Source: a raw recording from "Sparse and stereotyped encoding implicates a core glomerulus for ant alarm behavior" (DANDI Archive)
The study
The authors image the antennal lobe, the brain's first smell centre, in living Ooceraea biroi workers and ask how alarm pheromones are represented across its glomeruli, and how alike this is between individuals.

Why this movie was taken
It is one of many recordings, with different ants, alarm pheromones, general odorants and a paraffin oil control; nobody chose it for what it shows. A worker 92-99 days into adulthood (ObirOrco-QF2, 15xQUAS-GCaMP6s, ie1-DsRed) received 48% 6-methyl-5-hepten-2-one from 2.3 to 7.3 s. GCaMP6s in olfactory sensory neuron axons brightens as calcium rises. Two-photon imaging of the right lobe; up is lateral, right is anterior, though the picture may be rotated or mirrored. Left: fluorescence, dim planes brightened. Right: rise over the first two volumes, black 0% or less, white +169%; falls are not shown. Each frame is a maximum projection of 8 planes 15 µm apart (35-140 µm deep), so depths overlap. 40 frames, about 1.2 s apart, 0-47.18 s; 0.385 µm per pixel, each panel about 148 µm wide. Sideways shifts were corrected, but not depth drift or bleaching; movement can cause speckle, patches or bright edges at right.

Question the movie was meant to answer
Does fluorescence in the antennal lobe change around the odour pulse and, if so, where, when and for how long?

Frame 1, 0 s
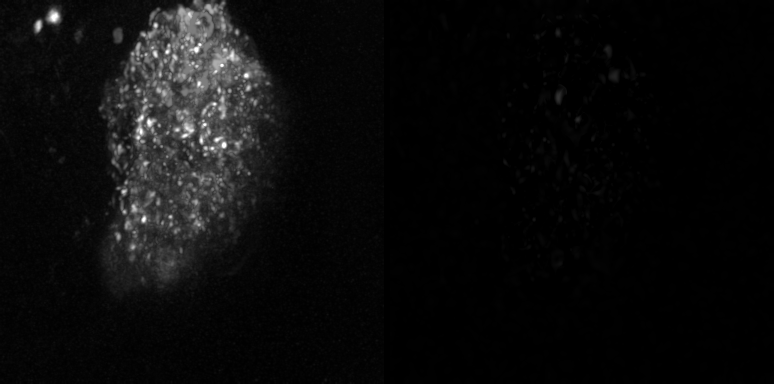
The axon terminals of the olfactory sensory neurons fill this antennal lobe and are at rest, since the odour does not arrive until 2.3 s. These neurons sit in the antenna, where odorant receptors paired with the co-receptor Orco open cation channels when a fitting molecule binds. Spikes then travel to the lobe, and calcium enters the terminals and drives transmitter release onto projection neurons and local interneurons. In insects generally, neurons sharing a receptor converge on one glomerulus; this ant has roughly 500, so an odour's identity can be read from which ones light up. GCaMP6s reports only the sensory input here, not the interneurons or output cells.

Resting GCaMP6s outlines an elongated lobe packed with bright puncta, probably axon varicosities and bundles, with a few rounded, glomerulus-like outlines laterally; the medial end is more diffuse. The rise map is almost empty, with faint scattered specks that form no glomerulus-sized patch. This frame helps define the baseline, so near-zero values are expected, and the specks could be noise, slight movement or weak spontaneous activity.

The test is whether 6-methyl-5-hepten-2-one, a ketone that serves as an alarm signal in some other ants, recruits a few glomeruli or many, and for how long.

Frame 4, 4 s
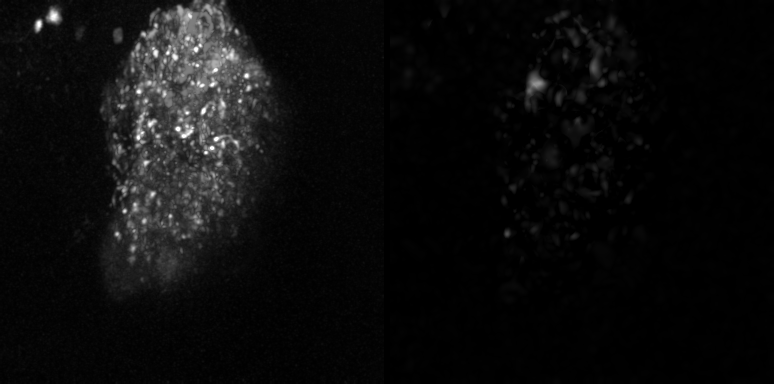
A small group of olfactory sensory terminals now appears to be answering the ketone: near the posterior edge of the lateral lobe, one compact patch rises well above anything seen before the pulse, about 1.3 s after odour onset. At roughly 10 µm across, it could be one glomerulus, or neighbours overlapping in depth. Axons sharing a receptor converge there, so the likely cause is ketone binding in the antenna, faster spiking and calcium entry at the terminals. Odour travel and GCaMP6s kinetics would add to the delay.

A weaker, elongated rise lies anterolaterally, and fainter rounded ones lie centrally; these remain tentative. Scattered speckle had already spread across the lobe in the volume labelled 2 s, around odour onset, and it persists, so slight movement is a better explanation for it than broad recruitment. Resting fluorescence barely changes overall, which fits sparse input. The patch must outlast this single volume to count as a sustained response.

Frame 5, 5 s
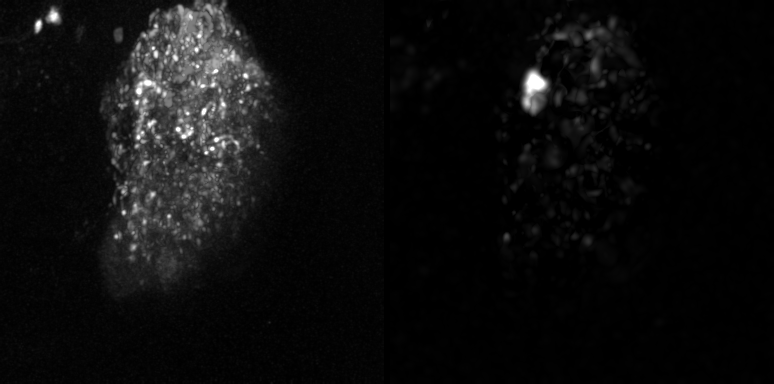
The posterior-edge terminals are now responding strongly to the ketone, with calcium still climbing about 2.5 s after onset while the odour is on. The tentative patch has persisted and grown into two touching compartments: the lateral one reaches the top of the rise scale, near +169%, and the medial one, only faintly streaked before, rises less. Each is roughly 9 µm across, so they are probably two neighbouring glomeruli whose receptors differ in sensitivity, although one unevenly driven glomerulus or overlap in depth could look similar.

The terminals themselves brighten here in the fluorescence image, including a curved row of varicosities, which makes movement an unlikely cause. Continued spiking probably brings in calcium faster than terminals clear it, with GCaMP6s integrating the rise.

The anterolateral streak and central patches barely grow, and the weak rises near the lateral tip remain ambiguous. Strong input is therefore still confined to this small cluster.

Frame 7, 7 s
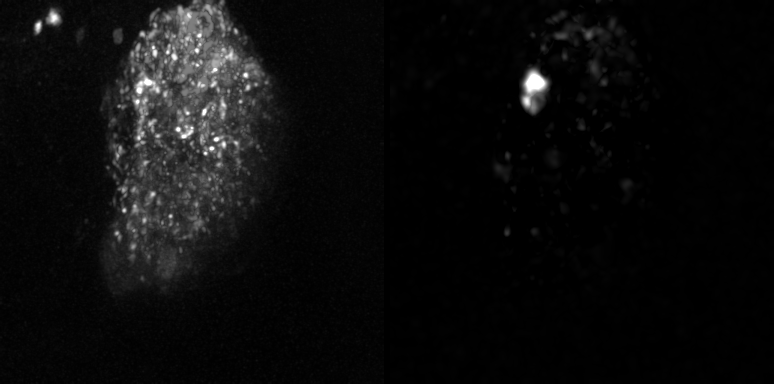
The ketone-driven terminals are holding their calcium high through to about the end of the pulse, with little sign of adaptation. The lateral compartment stays at the top of the rise scale, so further climbing or a slight sag there would be hidden, but its extent is almost unchanged. Sustained receptor current and spiking probably keep calcium entry balanced against clearance, although GCaMP6s decays slowly enough to smooth over a modest fall in firing.

The medial compartment responds unevenly: its posterior part brightened by 6 s and remains strong, while its anterior part stays weaker. This could mean a third small glomerulus, uneven innervation or overlap in depth.

The speckle across the lobe has largely faded while the cluster persists, which supports slight movement as its cause. Faint smooth patches remain at the centre and farther medially at both the posterior and anterior margins; these may be weakly driven glomeruli, but strong input has not spread.

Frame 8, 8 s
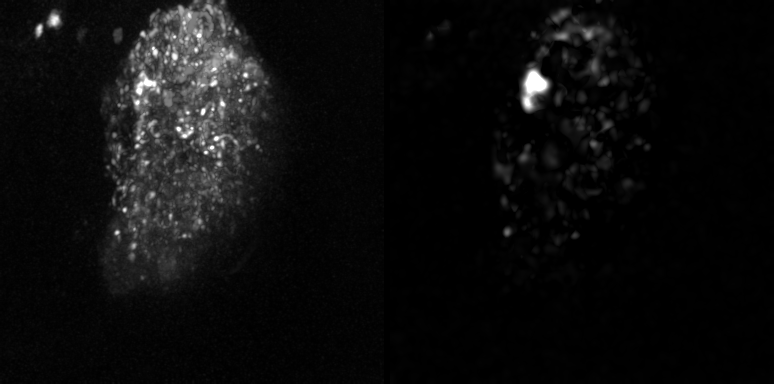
The strongly driven terminals still hold high calcium about 1 s after the pulse ended. The lateral compartment stays at the top of the rise scale, so an early decline there could be hidden. Odour lingering in the airflow or antenna, slow unbinding from receptors and slow GCaMP6s decay could each carry the signal past offset.

The medial compartment is splitting further: its posterior part stays bright, while its weaker anterior part has dimmed. Less strongly driven axons may be falling silent first, which would favour separate inputs, but one volume cannot exclude a shift in depth.

That caution matters because small specks and crescents have returned across the whole lobe, and faint rises also appear at the bright spots outside it. Slight movement of the brain, perhaps as the ant reacts or the airflow changes, explains this better than late recruitment of many glomeruli. The faint central and posterior-medial patches persist but remain tentative.

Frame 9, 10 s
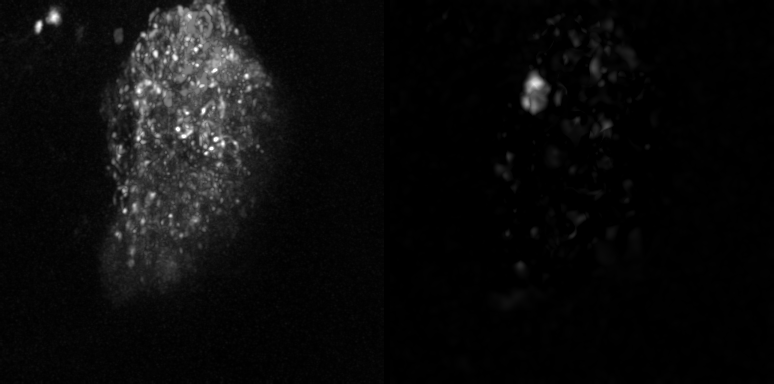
The ketone-driven terminals read much lower in this volume, about 2.4 s after the pulse ended, but this may be tissue movement more than recovery. The lateral compartment's rise roughly halves and drops below the top of the rise scale even at its core, and the terminals dim in the fluorescence image. As odour clears and receptor channels close, spiking should slow and calcium should be pumped out faster than it enters, so some real decline is expected here.

Two things argue against reading the whole drop that way. The lobe's fluorescence changes more between 8 and 10 s than between any two earlier volumes, so the planes probably cut it at a different depth. The touching compartments also move in opposite directions: the medial compartment's posterior part dims by half while its anterior part, weaker at 8 s, brightens to a moderate level. That weakens my suggestion at 8 s that its axons were falling silent first. The speckle is fading again, while faint central patches remain tentative. A true recovery must hold in the next volumes.

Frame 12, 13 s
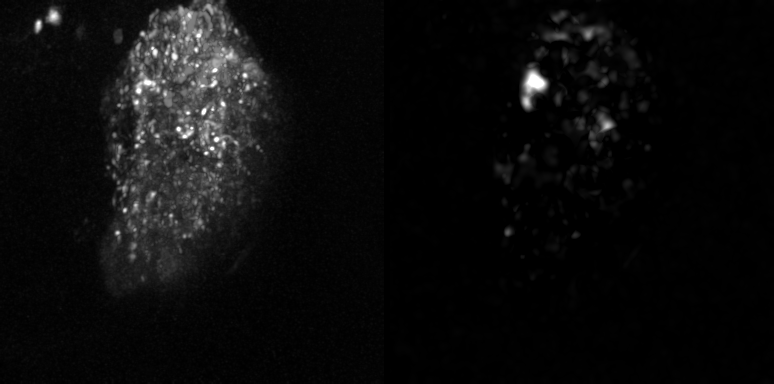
The lateral terminals still hold high calcium about 6 s after the pulse ended: part of the compartment again reads at the top of the rise scale from 11 s through 13 s, and the curved row of varicosities is brighter in the fluorescence image too. The drop at 10 s was therefore mostly a brief depth shift, easily produced when small glomeruli are sampled every 15 µm. The area at the top of the scale is nevertheless less than half of that at 8 s, so a slow decline has probably begun.

Persistent calcium could come from ketone lingering in the antenna, receptor neurons that keep spiking after the odour, or slow clearance. GCaMP6s decay alone probably would not hold so high a signal this long, although depth drift could inflate it.

The medial compartment's anterior part fades over these volumes and is almost gone by 13 s, while its posterior part stays bright. Faster recovery of a separate input would fit, but so would tilting tissue, because speckle returns across the lobe and a band appears near the lateral tip. A central rise also strengthens among bright varicosities; that coincidence keeps it tentative as late recruitment.

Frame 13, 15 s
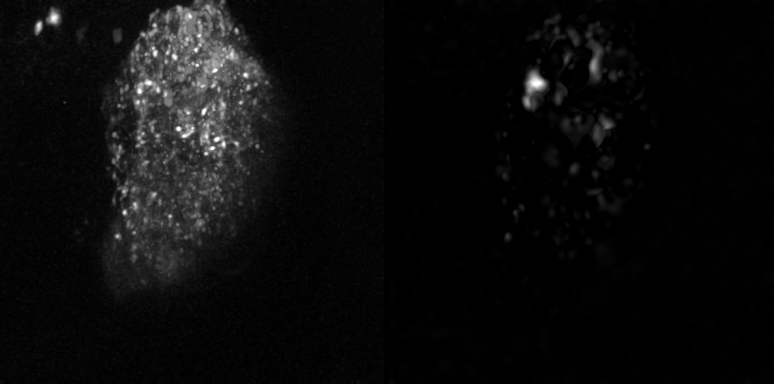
The ketone-driven terminals still hold raised calcium about 7 s after the pulse, but whether they have begun to recover is unclear. The lateral compartment falls below the top of the rise scale except for a core, and the medial compartment's posterior part dims, as if calcium were being cleared. Yet the medial compartment's anterior part, almost gone at 13 s, faintly reappears, repeating the pairing seen at 10 s. Its absence at 13 s therefore probably reflected a change in sampled depth, not the faster recovery I considered then. Slow clearance may be under way beneath this back-and-forth movement.

Varicosities and rounded outlines in the lateral lobe also change in the fluorescence image, supporting a shift in the tissue. A curved anterolateral band brightens beside a dark area, more like displaced structure than new input, although it lies near the early anterolateral streak. The central rise dips and breaks up in this same shifted volume, so one dim reading cannot decide whether axons there are responding late or bright varicosities are sliding through the sampled planes.

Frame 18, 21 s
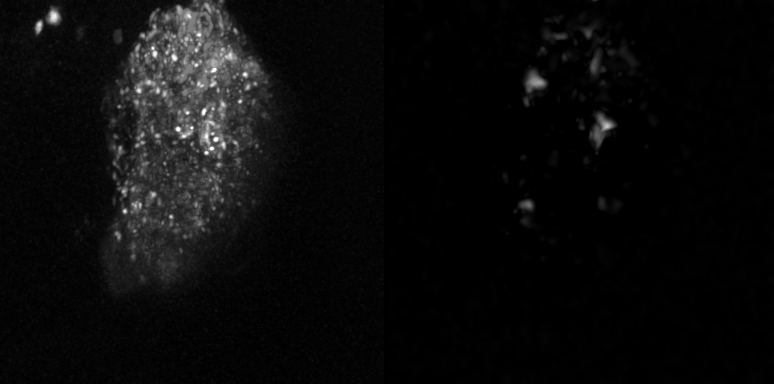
The ketone-driven terminals are now recovering, slowly: the lateral compartment keeps about half its earlier rise until about 17 s, then falls to a moderate level by 19 s and stays near it at 21 s, about 13 s after the pulse, while the medial compartment shrinks to a small remnant. The volumes with little speckle give the fairest comparison, and from 11 to 16 to 19 s the lateral rise falls by nearly two-thirds. That is better evidence of calcium clearance than the dip at 10 s. Fading receptor input is probably letting pumps empty the terminals, slower than GCaMP6s decay alone, although depth drift and bleaching could contribute.

The central rise has instead persisted and strengthened since 15 s, and now outshines the lateral compartment. Slowly responding or spontaneously active axons could produce it, but it lies among very bright varicosities whose arrangement has changed steadily since the start, so a lasting depth shift would also look like a rise. A posterior-medial patch appears clearly only at 21 s, and an anterior-medial one peaks at 19 s; both remain tentative.

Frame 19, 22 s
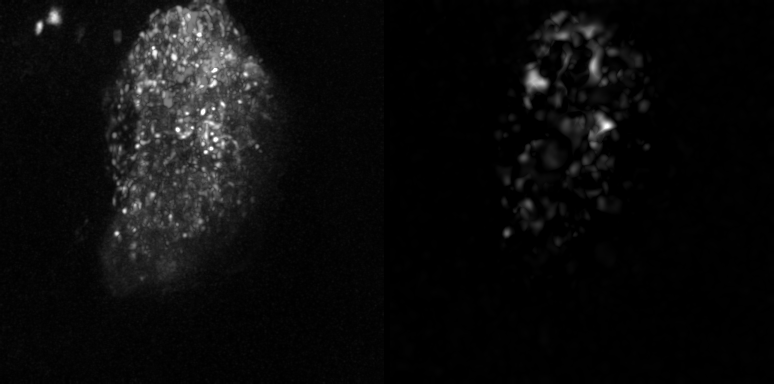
The lobe has probably shifted again, interrupting the view of the terminals' slow recovery. Over this single volume, specks, crescents and ring-like edges return through nearly the whole lobe, and varicosities change in the fluorescence image. Simultaneous recruitment of so many receptor types about 15 s after the pulse is unlikely.

The ketone-driven lateral compartment brightens modestly but keeps its shape, and the medial remnant persists beside it. Calcium therefore probably remains raised there, and the small rebound is better explained by a change in sampled depth than by renewed spiking, though a brief burst cannot be excluded.

The central rise gives mixed evidence: its anterior core nears the top of the scale while its posterior part breaks up. Axons sharing one input should brighten together, so displaced varicosities seem likelier, although separate inputs could also diverge. The curved anterolateral band also strengthens, as it did during earlier movement, and the posterior-medial patch fades, weakening the case for late input there.

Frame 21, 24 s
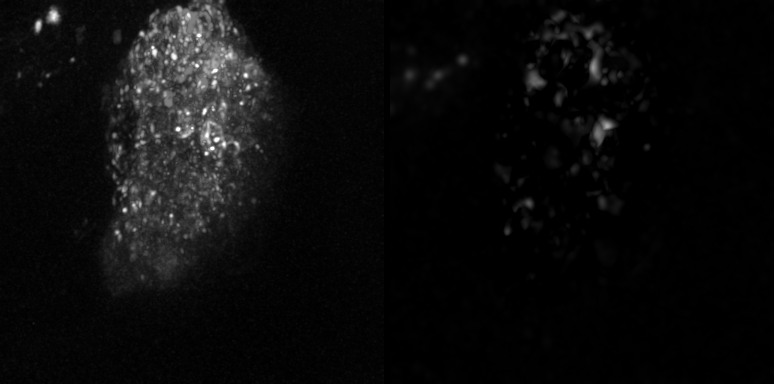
The ketone-driven terminals probably continue their slow recovery, but another depth shift obscures how much calcium has cleared. The lateral compartment nearly holds its level at 23 s, then drops to a moderate rise at 24 s, about 17 s after the pulse and somewhat below its level at 19 to 21 s. Its rebound therefore lasted only as long as the lobe-wide speckle, which now thins sharply, favouring changed sampling over a burst of spikes.

A new group of small spots appears posterior to the lobe in both fluorescence and the rise map. Structures outside the lobe have probably moved into the sampled planes, although brief activity in stray fibres is possible. The medial remnant almost disappears. A small patch just anteromedial to it is not a new response, because it has come and gone since 4 s with little trend.

Central varicosities now outline a ring, perhaps a glomerulus's rim, and the adjoining rise changes shape without vanishing. Displacement still explains this better than late input, but its persistence leaves slow activity possible.

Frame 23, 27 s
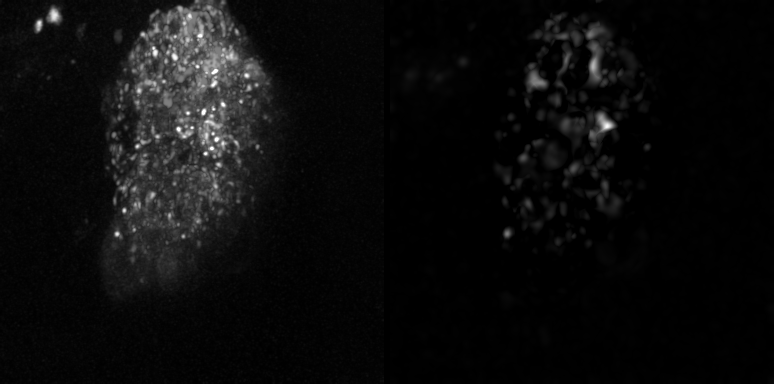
The ketone-driven terminals have not finished recovering about 19 s after the pulse, but their calcium is probably still falling. The lateral compartment keeps the same shape and a moderate rise from 24 to 27 s, which looks like a halt. Speckle returns over these volumes, however, and movement of this kind has inflated the compartment before. Against 22 and 23 s, when speckle was about as heavy, the rise at 27 s is roughly 40% lower. Fading residual spiking or slow clearance would fit, although a lasting depth shift could also leave an offset that never returns to zero.

The spots posterior to the lobe fade in both fluorescence and the rise map as the speckle returns, supporting displaced structures over activity in stray fibres. The central ring of varicosities breaks up too, while the rise beside it loses its posterior part and keeps a bright anterior core, again favouring displacement. A thin curved strip along a dark rounded area strengthens beside the small anteromedial patch, more like a glomerular edge than filled terminals.

A smooth disc about 9 µm across strengthens slightly near the lobe's centre. Its glomerulus-like form allows weak late input, but it brightens during movement, so it remains tentative.

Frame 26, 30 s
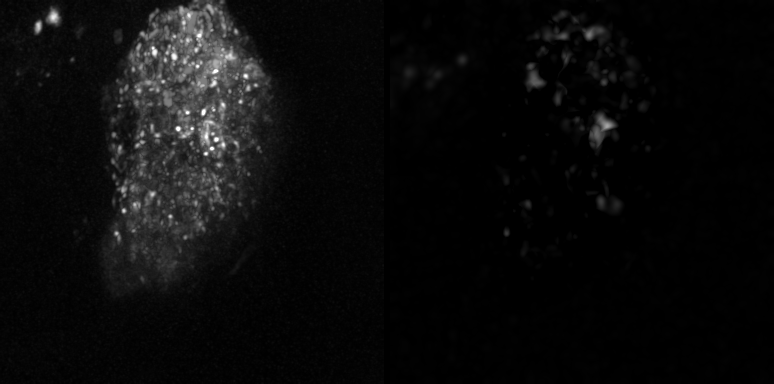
The ketone-driven terminals still hold a residual calcium signal almost 23 s after the pulse, and any clearance is now slow. The lateral compartment dims at 28 s, brightens at 29 s and dims again at 30 s with nearly the same shape, following the lobe-wide speckle. Its level in the two quiet volumes, 28 and 30 s, is slightly below that at 24 s. It outlasts the speckle, so weak residual spiking or slow clearance remains possible, as does a lasting depth offset.

The lobe appears to move between sampling positions: speckle thins at 28 s, returns at 29 s and nearly vanishes at 30 s, as faint spots reappear posterior to the lobe. Muscle or haemolymph pumping could drive this, but that is a guess. The smooth central disc follows the same sequence and disappears by 30 s, so the weak late input I allowed there at 27 s is unlikely. The anterolateral band collapses too, favouring displacement.

The central rise persists with its posterior part restored, and a rounded anterior-medial patch also survives; both could be slow input or lasting offsets.

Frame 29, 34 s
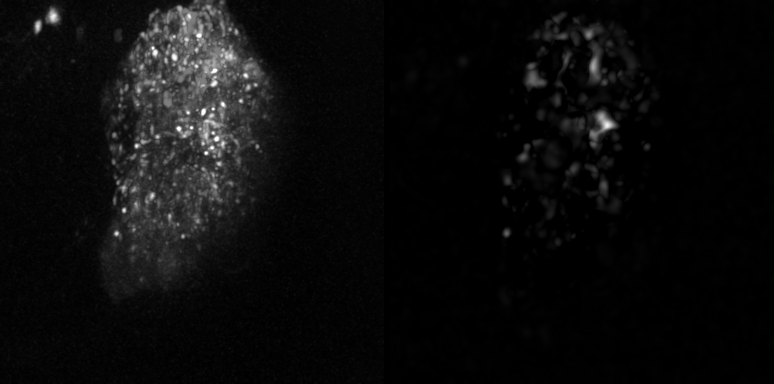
The ketone-driven terminals still show a residual calcium signal almost 27 s after the pulse, and it is probably still shrinking slowly. The lateral compartment brightens at 33 s but returns to a moderate level at 34 s. That single-volume rise accompanies returning speckle, so changed sampling is likelier than renewed spiking. The level at 34 s is about a third below that at 25 s, when speckle was equally strong. Slow clearance or fading firing could produce this, with a lasting depth offset beneath it.

The lobe seems to have moved back to an earlier sampling position. As speckle spreads from 33 s, the spots posterior to the lobe fade, the faint central disc returns and the anterolateral band reappears by 34 s. The central rise follows the same pattern as at 22 and 27 s: its anterior core brightens toward the top of the scale while its posterior part shrinks. The anterior-medial patch dims too, weakening the slow input I allowed there at 30 s. These repeated pairings favour shifting varicosities and glomerular edges over late recruitment, although real activity beneath the central core cannot be excluded.

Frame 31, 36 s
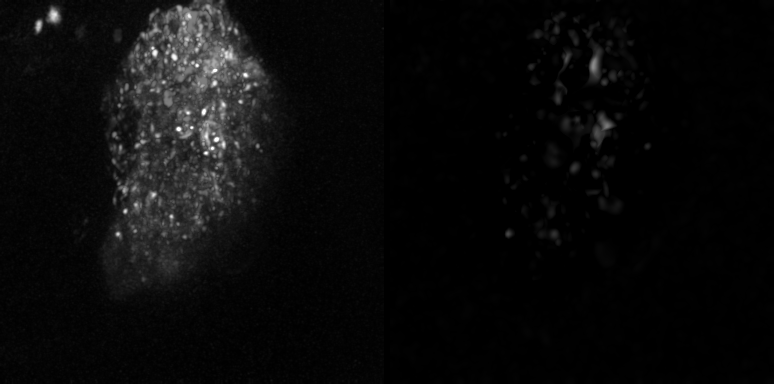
The ketone-driven terminals fall close to their baseline calcium for the first time since the pulse, about 29 s after it ended. The lateral compartment dims to a weak rise at 35 s and leaves only small remnants at 36 s, a sharper fall than the slow decline since about 24 s. If the last receptor-driven spiking stopped, pumps could clear the terminals and GCaMP6s could decay over two volumes. But an abrupt fall at the end of a slow decline also fits the compartment slipping between sampled planes, so recovery needs to hold.

Speckle thins at the same time, yet the anterolateral band and the thin curved strip beside the dark rounded area persist, and the spots posterior to the lobe do not reappear. The lobe has therefore not simply returned to its position at 30 s. The central core halves, while its posterior part fades less and later. Uneven dimming during movement favours displaced varicosities over one sustained late input.

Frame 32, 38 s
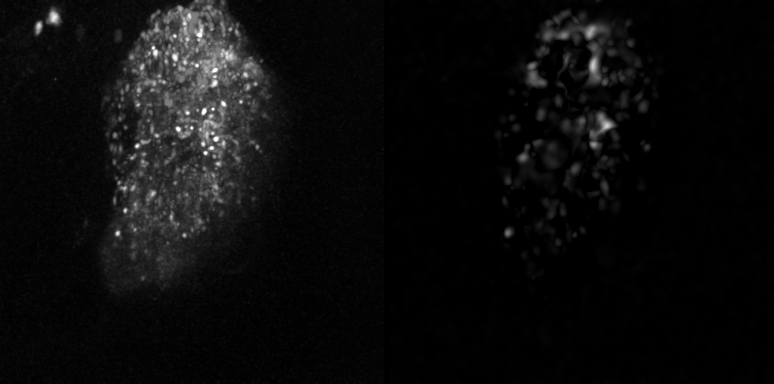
The ketone-driven terminals did not stay near baseline: a moderate rise returns to the lateral compartment within one volume, about 30 s after the pulse. The drop I tentatively read as recovery at 36 s was therefore probably at least partly a sampling change. Renewed spiking is less likely, because no second odour pulse is recorded and the rebound comes as specks and crescents spread through the lobe again. The rebound reaches less than half the rise seen at 22 and 23 s under equally heavy speckle, so calcium has probably kept falling beneath these swings. Slow clearance or weak firing may still leave a little, but the true baseline is hard to judge from any single volume.

Other structures repeat the pattern of 34 s. The faint central disc grows clearer, the anterolateral band and another near the lateral tip brighten, and the anterior-medial patch fades. The central rise brightens at its anterior core while its posterior part breaks up, leaving one small bright spot. Such coordinated reappearance favours the lobe returning to an earlier position over late recruitment of these glomeruli.

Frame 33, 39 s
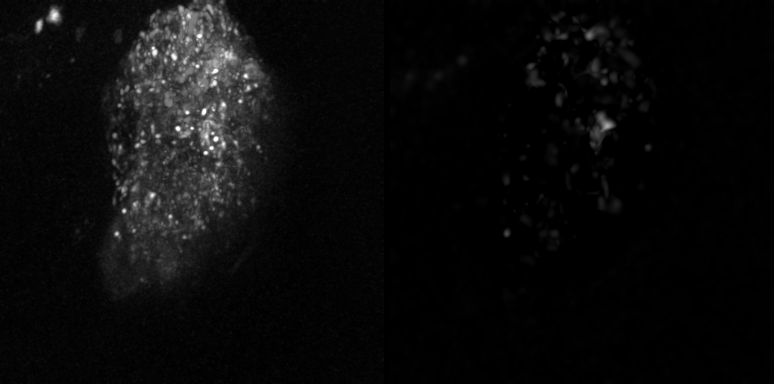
The ketone-driven terminals still carry a small residual signal about 31 s after the pulse: the lateral compartment dims but keeps its shape. Because the speckle thins across the lobe at the same time, the dimming over this one volume probably reflects changed sampling more than fresh clearance. The persistence does show that the near-baseline level at 36 s was not a settled recovery. Weak residual firing, slow calcium clearance or a lasting depth offset could all leave this remnant.

The lobe appears to have swung back close to its position at 30 s. Faint spots reappear posterior to it, central varicosities again outline a ring, the anterolateral band collapses and the central disc nearly vanishes. At that matching position the lateral compartment was about twice as bright, so calcium has probably fallen further over these 8 s. The anterior-medial patch returns faintly, and the central rise regains its posterior part beneath a still-bright core. Repeated return of the same set, with no new odour, favours displaced tissue over late recruitment, although slow activity in the central core remains possible.

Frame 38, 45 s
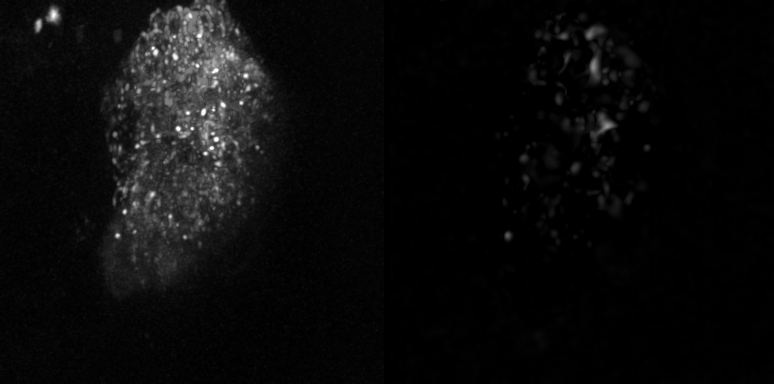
The ketone-driven terminals may be close to resting calcium by now, but tissue movement hides when they got there. The lateral compartment almost vanishes at 40 s, partly returns by 42 s, strengthens at 44 s and is weak again at 45 s, about 38 s after the pulse. Calcium clearance alone would not reverse like this, and the peak coincides with the heaviest lobe-wide speckle. A second near-disappearance, like that at 36 s, suggests that much of the late signal is a sampling offset, although a little slow clearance or weak firing could remain.

The anterolateral band jumps up at 40 s while the spots posterior to the lobe are still faintly visible, so the lobe moves through intermediate positions, not just the two I implied earlier. The central disc brightens and fades with the speckle, and the central rise again loses its posterior part. Its core persists, leaving slow activity possible but unproven.

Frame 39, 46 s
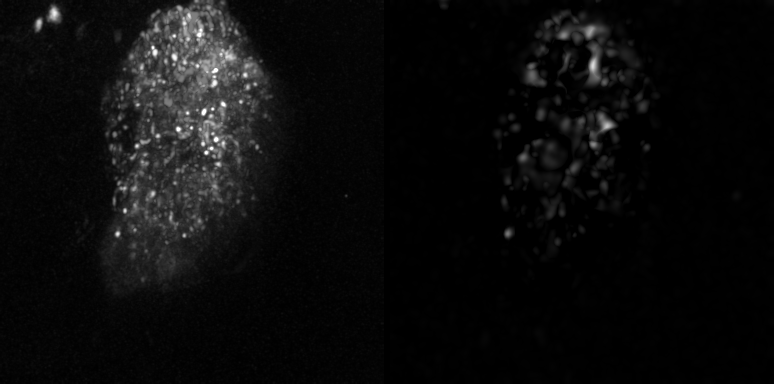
The ketone-driven terminals still cannot be called fully recovered: the lateral compartment returns from a weak to a moderate rise in one volume, almost 39 s after the pulse. Renewed spiking is unlikely, because specks and crescents spread through the lobe at the same moment, the anterolateral band brightens and the central disc sharpens. The lobe has probably swung back to the position seen at 38 s, as the small bright spot beside the central core also strengthens. The lateral rise is nearly what it was then, so little further calcium has cleared in 8 s and much of what remains may be an offset.

The central core brightens by about a third together with its neighbours, so it too follows tissue position. Slow calcium there remains possible, but an offset among bright varicosities explains it more simply.

The input best supported across the movie is still the small posterior-edge cluster, which rose during the pulse, outlasted it by about 10 s and then declined gradually. Its last traces, and any true return to rest, are now hidden by movement.

